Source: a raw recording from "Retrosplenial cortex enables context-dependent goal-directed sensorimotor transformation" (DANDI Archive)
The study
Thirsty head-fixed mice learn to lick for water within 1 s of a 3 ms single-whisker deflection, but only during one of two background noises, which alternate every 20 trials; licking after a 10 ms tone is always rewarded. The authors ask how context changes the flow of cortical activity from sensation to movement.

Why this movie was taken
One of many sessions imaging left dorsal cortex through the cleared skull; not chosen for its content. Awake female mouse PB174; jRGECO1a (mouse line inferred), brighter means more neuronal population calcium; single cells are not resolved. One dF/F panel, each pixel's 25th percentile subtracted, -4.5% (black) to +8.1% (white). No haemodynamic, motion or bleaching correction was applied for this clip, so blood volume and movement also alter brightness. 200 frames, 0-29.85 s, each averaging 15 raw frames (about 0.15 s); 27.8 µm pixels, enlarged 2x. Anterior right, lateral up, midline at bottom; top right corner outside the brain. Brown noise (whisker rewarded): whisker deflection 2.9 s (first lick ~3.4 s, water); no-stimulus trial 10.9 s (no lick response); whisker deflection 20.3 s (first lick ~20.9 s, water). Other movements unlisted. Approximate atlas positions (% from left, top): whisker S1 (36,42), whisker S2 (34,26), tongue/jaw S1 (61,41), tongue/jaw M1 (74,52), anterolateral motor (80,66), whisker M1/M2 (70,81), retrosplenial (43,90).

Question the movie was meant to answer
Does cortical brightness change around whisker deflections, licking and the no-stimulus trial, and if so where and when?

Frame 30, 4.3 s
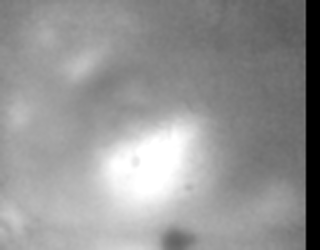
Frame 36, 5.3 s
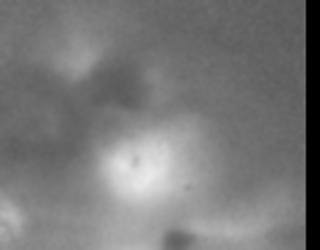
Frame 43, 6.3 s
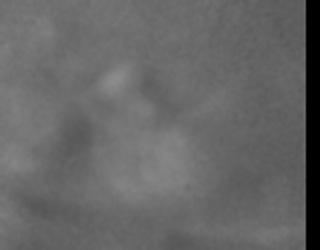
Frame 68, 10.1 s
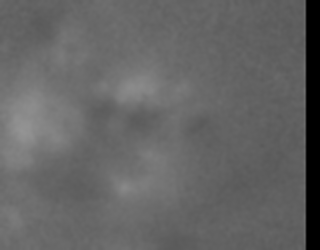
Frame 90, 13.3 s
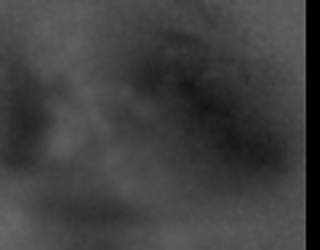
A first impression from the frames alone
A small lateral satellite accompanies limb S1, rewarded or not. Seen: the same narrow oblique patch is bright with limb S1 at 4.2-5.8, 17.9 and 22.9-24.6 s. The 17.9 s case has no reward. It is weak at 3.3 s and not evident at 22.1 s, although limb S1 is already active. Established: S1 body areas have partner representations in S2. Inference: this is probably limb or trunk S2. Its weakness during the pre-lick rise suggests the early limb signal has a different origin (arousal, motor preparation or movement onset) from the later bouts, which may be reafferent sensation.

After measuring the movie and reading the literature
Limb cortex and its lateral partner brighten together
In five movies from four mice, a small oblique patch to the side of the limb and trunk touch cortex brightened together with it, before licking as well as after water; it is probably, but not provably here, the limb or trunk part of the second touch area.

The identity of the patch is not tested here: no limb stimulation, limb video or haemodynamic correction is available. What is seen is that when limb and trunk touch cortex (S1) flares, a small oblique patch to its side flares too. With a mask drawn from this mouse's other movie, the patch minus its ring follows limb S1 at r 0.96, against at most 0.29 for time-shifted traces and none positive beyond 0.03 for nine displaced masks. It is bright at 4.2-5.3 s, at 17.7-17.9 s without reward, and at 22.5-24.3 s.

It is present in 5 of 5 calcium movies from 4 mice; masks drawn on one half of a movie predict the other half in 10 of 10 tests, r 0.75-0.97. In the single tdTomato movie there is no island, and the same masks vary about seven times less, though weak correlation with limb (up to 0.49) remains. Blood or movement is therefore unlikely, not excluded.

The likely identity is hindlimb or trunk second touch cortex (S2). A rodent S2 map places trunk and hindlimb caudally, near auditory sites (agouti), and mouse hindlimb S2 has been targeted at AP -1.3, ML 3.9, roughly 0.8 mm from my landmark estimate. Posterior limb/trunk S1 dominates the fit in 3 of 5 movies and shares it equally with anterior S1 in 2. Against it, partner positions did not shift consistently with the S1 seed, and the first frames after both tones and one whisker deflection carry more patch signal than limb predicts, so auditory or whisker activity may mix in.

The further claim, that pre-lick weakness shows a different origin, is not supported. At 3.3 s the patch is already about eight SD above quiet with an ordinary ratio. Over 12 events in five movies the ratio was lower early in 6 and not lower in 6. Over 13 events, residuals are positive or negative according to how limb S1 is measured, and not different from zero with posterior and anterior limb modelled separately; a simulated halving is detected. The real dip at 3.45-3.6 s coincides with activity moving forward within S1. Smaller effects cannot be excluded, and 0.15 s averaging hides short delays.

The source paper, searched by keyword, lists no limb or trunk seed. The nearest paper opened, PMC10861531, already establishes a mouse hindlimb S2, and S1-S2 pairing is known anatomy. What is new is only its description in these task movies.

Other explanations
(1) Separate origin of the pre-lick limb signal (first reader): about 8%. For: raw-limb residuals are negative and frames 24-25 dip. Against: the sign reverses with ring subtraction; at that dip activity lies forward within S1 (posterior/anterior 2.43/4.44 and 1.47/3.96, against 4.38/5.02 at 4.2 s).
(2) Posterior auditory or whisker S2, alone or mixed in: about 18% as the main identity. For: adjacent; high ratio in the first post-stimulus frames, with the auditory site already rising. Against: patch follows limb outside listed events, r 0.56-0.93.
(3) Global brightening or display: about 5% for the patch. Ring subtraction and displaced masks reject it in PB174_93. In the other four movies one displaced mask each reached r 0.25-0.52, below the satellite's 0.87-0.96. Broad brightening probably explains the impression of early weakness.
(4) Blood volume or motion: about 5%. tdTomato local signal is about seven times smaller, but only one control mouse, and weak positive r (to 0.49) remains.

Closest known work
Nearest: PMC10861531 (opened, passages): mouse hindlimb S2 (AP -1.3, ML 3.9) inhibited and recorded by photometry, with responses to hindpaw stimuli. Same: a limb S2 distinct from barrel cortex. Differs: no widefield co-activity during a licking task; that description in awake task movies is all that is left as new.
PMC6339897 (opened, passages): agouti S2 with trunk and hindlimb caudal, near auditory sites; says S1 and S2 are densely and topographically connected in all rodents studied, including mouse, citing Carvell and Simons (not opened). Differs: species, method.
PMC4909937 (opened, passages): seed maps from hindlimb S1 in awake mice; the text reports motor-cortex partners, not a lateral one.
PMC5328594 (opened, passages): widefield seed and spike-triggered maps include HLS1; this pair not reported in the passages.
PMC6814845 (opened, passages): hindlimb and forelimb stimulation under voltage dye; window includes secondary areas.
PMC10097678 (opened, passages): forelimb proprioception widefield; passages concern S1 and M1.
PMC8514445, PMC10073205 (opened, passages): tail/whisker mapping and forelimb motor maps; no such pair in the passages.
PMC6972923 (abstract only): mouse whisker S2 map.

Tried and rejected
Bout counting: satellite rises over 0.2% at 33 of 34 limb bouts near listed events and 24 of 32 away, but at 46-61% of random times, so the count is weak evidence and is not relied on.
Raw seed correlation is dominated by broad brightness. Global regression keeps the satellite in PB174, PB173 and PB178, weak in PB188, but can create anticorrelation.
First tdTomato mask gave r 0.84 from the step at about 26 s, then 0.59 before it; it was fitted to that movie, so the calcium masks were used.
Early/late ratios are unstable where the ring rises with limb (one was -21), so residuals were used. Best partner pixels shifted in some seeds, e.g. (98,45) and (105,42) in the other PB174 movie, and between halves, e.g. (98,54) and (86,62); no S2 somatotopy claimed.
Raw averaging: 15 raw frames per 0.15 s hide any S1-S2 delay below one frame and blur the whisker/tone response into limb onset. Local filtering creates dark rims but not an isolated partner at one site across mice. The 25th-percentile offset is constant per pixel and cannot create co-fluctuation. A 30-s excerpt per movie limits bout number.

